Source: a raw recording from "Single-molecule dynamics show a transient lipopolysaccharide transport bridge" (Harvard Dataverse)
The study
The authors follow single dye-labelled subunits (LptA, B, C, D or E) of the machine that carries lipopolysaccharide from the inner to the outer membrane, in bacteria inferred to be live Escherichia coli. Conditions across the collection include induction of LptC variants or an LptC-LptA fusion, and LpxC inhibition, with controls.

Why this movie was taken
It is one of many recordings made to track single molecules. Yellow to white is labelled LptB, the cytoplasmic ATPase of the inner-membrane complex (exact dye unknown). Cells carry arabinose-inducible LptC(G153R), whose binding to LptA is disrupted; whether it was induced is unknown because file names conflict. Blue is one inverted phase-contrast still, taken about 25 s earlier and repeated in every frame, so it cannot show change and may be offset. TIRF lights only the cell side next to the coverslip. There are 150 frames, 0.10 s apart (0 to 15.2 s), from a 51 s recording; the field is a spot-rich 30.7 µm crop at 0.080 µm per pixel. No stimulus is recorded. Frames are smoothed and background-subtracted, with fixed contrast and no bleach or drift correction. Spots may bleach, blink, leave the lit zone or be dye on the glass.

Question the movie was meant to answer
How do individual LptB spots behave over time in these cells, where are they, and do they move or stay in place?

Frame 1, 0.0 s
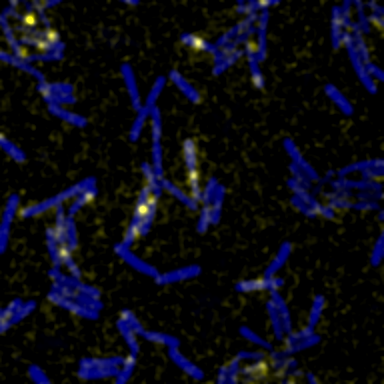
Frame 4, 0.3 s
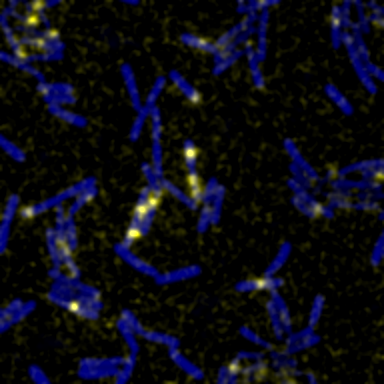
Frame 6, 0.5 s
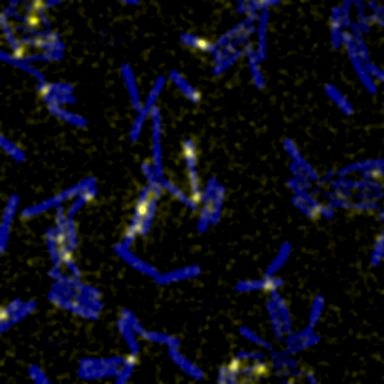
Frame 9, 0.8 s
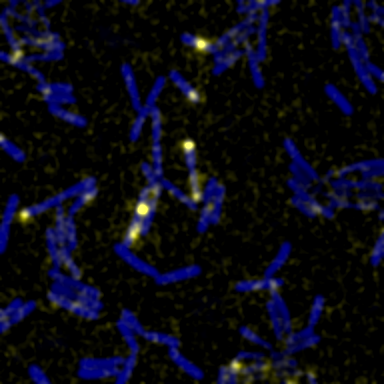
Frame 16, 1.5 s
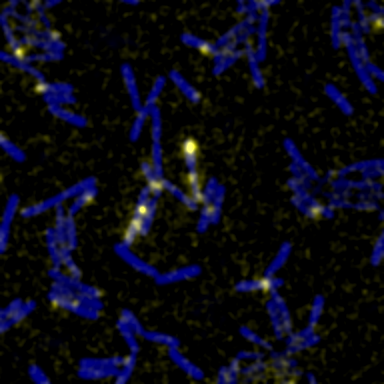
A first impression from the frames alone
The spread LptB state may be soluble LptB, so condensing foci could be ATPase molecules docking on and leaving the membrane complex. Seen: the upright rod repeatedly alternates between compact foci and weak signal filling much of its length. The change takes one to a few frames (focus lost at 1.7 s, 4.0 s and 6.5 s, regathered at 2.7 s, 4.2 s and 7.8 s). The notes read the spread state as fast membrane diffusion or several molecules. Known: LptB is a cytoplasmic ATPase with no membrane-spanning segment, held at the membrane by LptF and LptG, and soluble proteins diffuse far faster than membrane complexes. Inference: part of the rod-filling signal could be LptB off the complex, and a focus could mark docking. The mobile state would then report subunit exchange, not loss of the LptC-LptA bridge, which changes what a larger mobile fraction means. Fast soluble LptB could also cover micrometres in a few frames, weakening the assumption that distant spots must be different molecules. Free dye or unincorporated tagged protein is the main mundane alternative.

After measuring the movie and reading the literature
Rod's light dims and reappears; docking not shown
In one E. coli rod, which looks like two cells end to end, bright spots of the transport ATPase LptB come and go over a faint glow, but the upper cell lost light in 10 of its 11 spot losses and the glow rose in only 4 of 10, so the movie does not show LptB docking from a soluble pool.

First, what is missing: no strobed tracking, no labelled LptF, no dye-only strain and no second movie. The mechanism behind the changing light in this rod is untested, and everything below concerns one rod in one movie.

LptB drives lipopolysaccharide export from the cytoplasmic side of the inner membrane, bound to LptF and LptG. The proposal was that a rod alternating between foci and glow shows LptB docking onto, and leaving, that complex.

The alternation is real, but the 'rod' is two compartments end to end, with a shared dip in phase and fluorescence and nearly independent signals (r=0.15). Some quoted transitions join them: the focus lost at 4.0 s is in the upper cell, the one gained at 4.2 s in the lower.

Nor does a constant amount of light gather and spread. Total falls in 10 of 11 upper and 17 of 18 lower focus losses, and rises in 11 of 11 and 16 of 18 gains. Because events are defined by peak brightness, direction is partly built in. Falling light does not exclude detachment either: simulated soluble protein shows 0.09-0.29 of surface brightness in TIRF. But a membrane complex sliding round the cell also dims, to 0.19-0.37.

The sharper test is depletion: docking should lower the glow and undocking raise it. Glow rose at 4 of 10 losses (mean -484±263) and fell at 6 of 11 gains (-74±472), no better than chance. The slope of glow on focus flux is -0.15±0.08; synthetic foci with no depletion give -0.20, and depletion of 0.3 gives -0.45. Large depletion is excluded; 0.1, plausible in a shallow field, is not.

Against my reading, broad frames are mixed: of 25, two PSFs win 11, one wide blob 9 (5 saturated), 5 tie. Frame 62 shows two spots after one focus, but a few broad frames could hold a fast molecule. Light also often lingers for some frames after a loss. Long dark periods show no more frame-to-frame structure than background (0.05 vs 0.06), which fits steady haze or fast label equally.

TIRF projection, 100 ms averaging, smoothing, clipping and sampled stills could together produce apparent spreading and condensing. The likeliest account is ordinary: a few slow membrane-bound complexes leaving the lit face, blinking or bleaching, over haze. Membrane attachment is inferred.

The source paper could not be opened. The nearest opened paper, PMC9769973, resolves bound and free type III secretion subunits; nothing comparable is demonstrated here. The caution that mobile LptB need not be bound to LptFG stays fair.

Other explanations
1. Soluble LptB docking and undocking (the finding), about 10%. FOR: LptB has no membrane span (established); structureless glow is what fast soluble protein gives (simulated 0.16-0.28, noise-free; membrane D 0.1-1 gives 0.45-0.82); TIRF would dim detached protein to 0.09-0.29 of surface brightness, so falling totals do not refute it. AGAINST: fitted slope of glow on focus flux -0.15±0.08; injected foci with zero depletion give -0.20±0.06, and depletion 0.1, 0.2, 0.3 gives -0.24, -0.36, -0.45. 0.3 is excluded, 0.2 unlikely, 0.1 NOT excluded. By event, glow moves as predicted in 4 of 10 losses and 6 of 11 gains, no better than chance; gains alone are too noisy to exclude it.
2. A soluble or unincorporated LptB pool is part of the glow, without visible exchange, about 30% (compatible with the best explanation). FOR: glow is 2-3 times that of 2 spot-poor cells; glow and spot brightness correlate across cell pixels (rho 0.81), though shared optics does the same. No label-free control.
3. Glow mostly autofluorescence, free dye or out-of-focus light, about 50%. FOR: structureless glow in 2 of 2 spot-poor cells; steady between two dark blocks (10,160 and 11,680). AGAINST: differs between cells.
4. Long dark glow made by a few membrane molecules, below 10%: relative residual about 0.4 including noise, against 0.75-1.3 for 4 simulated membrane molecules.
5. Imaging and excerpting: TIRF projects a 3D path onto one lit face, so leaving it looks like vanishing; 100 ms averaging blurs fast molecules into glow; smoothing merges close spots; clipping at 0 and 255 distorts totals; sampled stills hid that loss and gain were in different cells. Together these could produce the apparent spreading and condensing. Drift or splicing: no sign.

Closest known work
Nearest opened: PMC9769973 (passages), 3D single-molecule tracking of type III secretion parts, including the ATPase, in live Yersinia. Same: cytosolic subunits of an envelope export machine with bound and freely diffusing populations (eYFP D about 9; SctQ 1.3 and 4.8 um2/s), with SctQ exchange known from FRAP. Differs: other machine, and diffusion states resolved. What is left as new here: nothing demonstrated, only the untested idea for LptB.
PMC5082905 (passages opened): LptB groove binds LptFG coupling helices; coupling-helix substitutions compromise assembly. No live-cell exchange.
PMC5548808 (passages opened): LptB2FG structure; no exchange in the passages read.
PMC8727689 (passages opened): Lpt stability when LPS synthesis is blocked; no LptB motion.
PMC4295842 (not opened): dynamic cytosolic C-ring of the injectisome.
PMC12075633 (not opened): in vitro subunit dynamics of an ECF transporter; there the membrane S-component leaves.
No live-cell measurement of LptB leaving LptFG was found in 10 searches.

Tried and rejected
Loss of light as disproof of detachment: rejected, simulated TIRF dims soluble protein too. Negative raw slope as evidence for docking: rejected, fitting bias alone gives -0.20. Broad frames as proof of soluble LptB, or all as proof of two emitters: both rejected, 25 frames split 11/9/5. Spot return as proof of blinking: rejected, 0.38 um shift. Low frame-to-frame correlation as proof of soluble LptB: rejected, static haze plus noise gives the same. A check failed on a syntax error and gave no data.

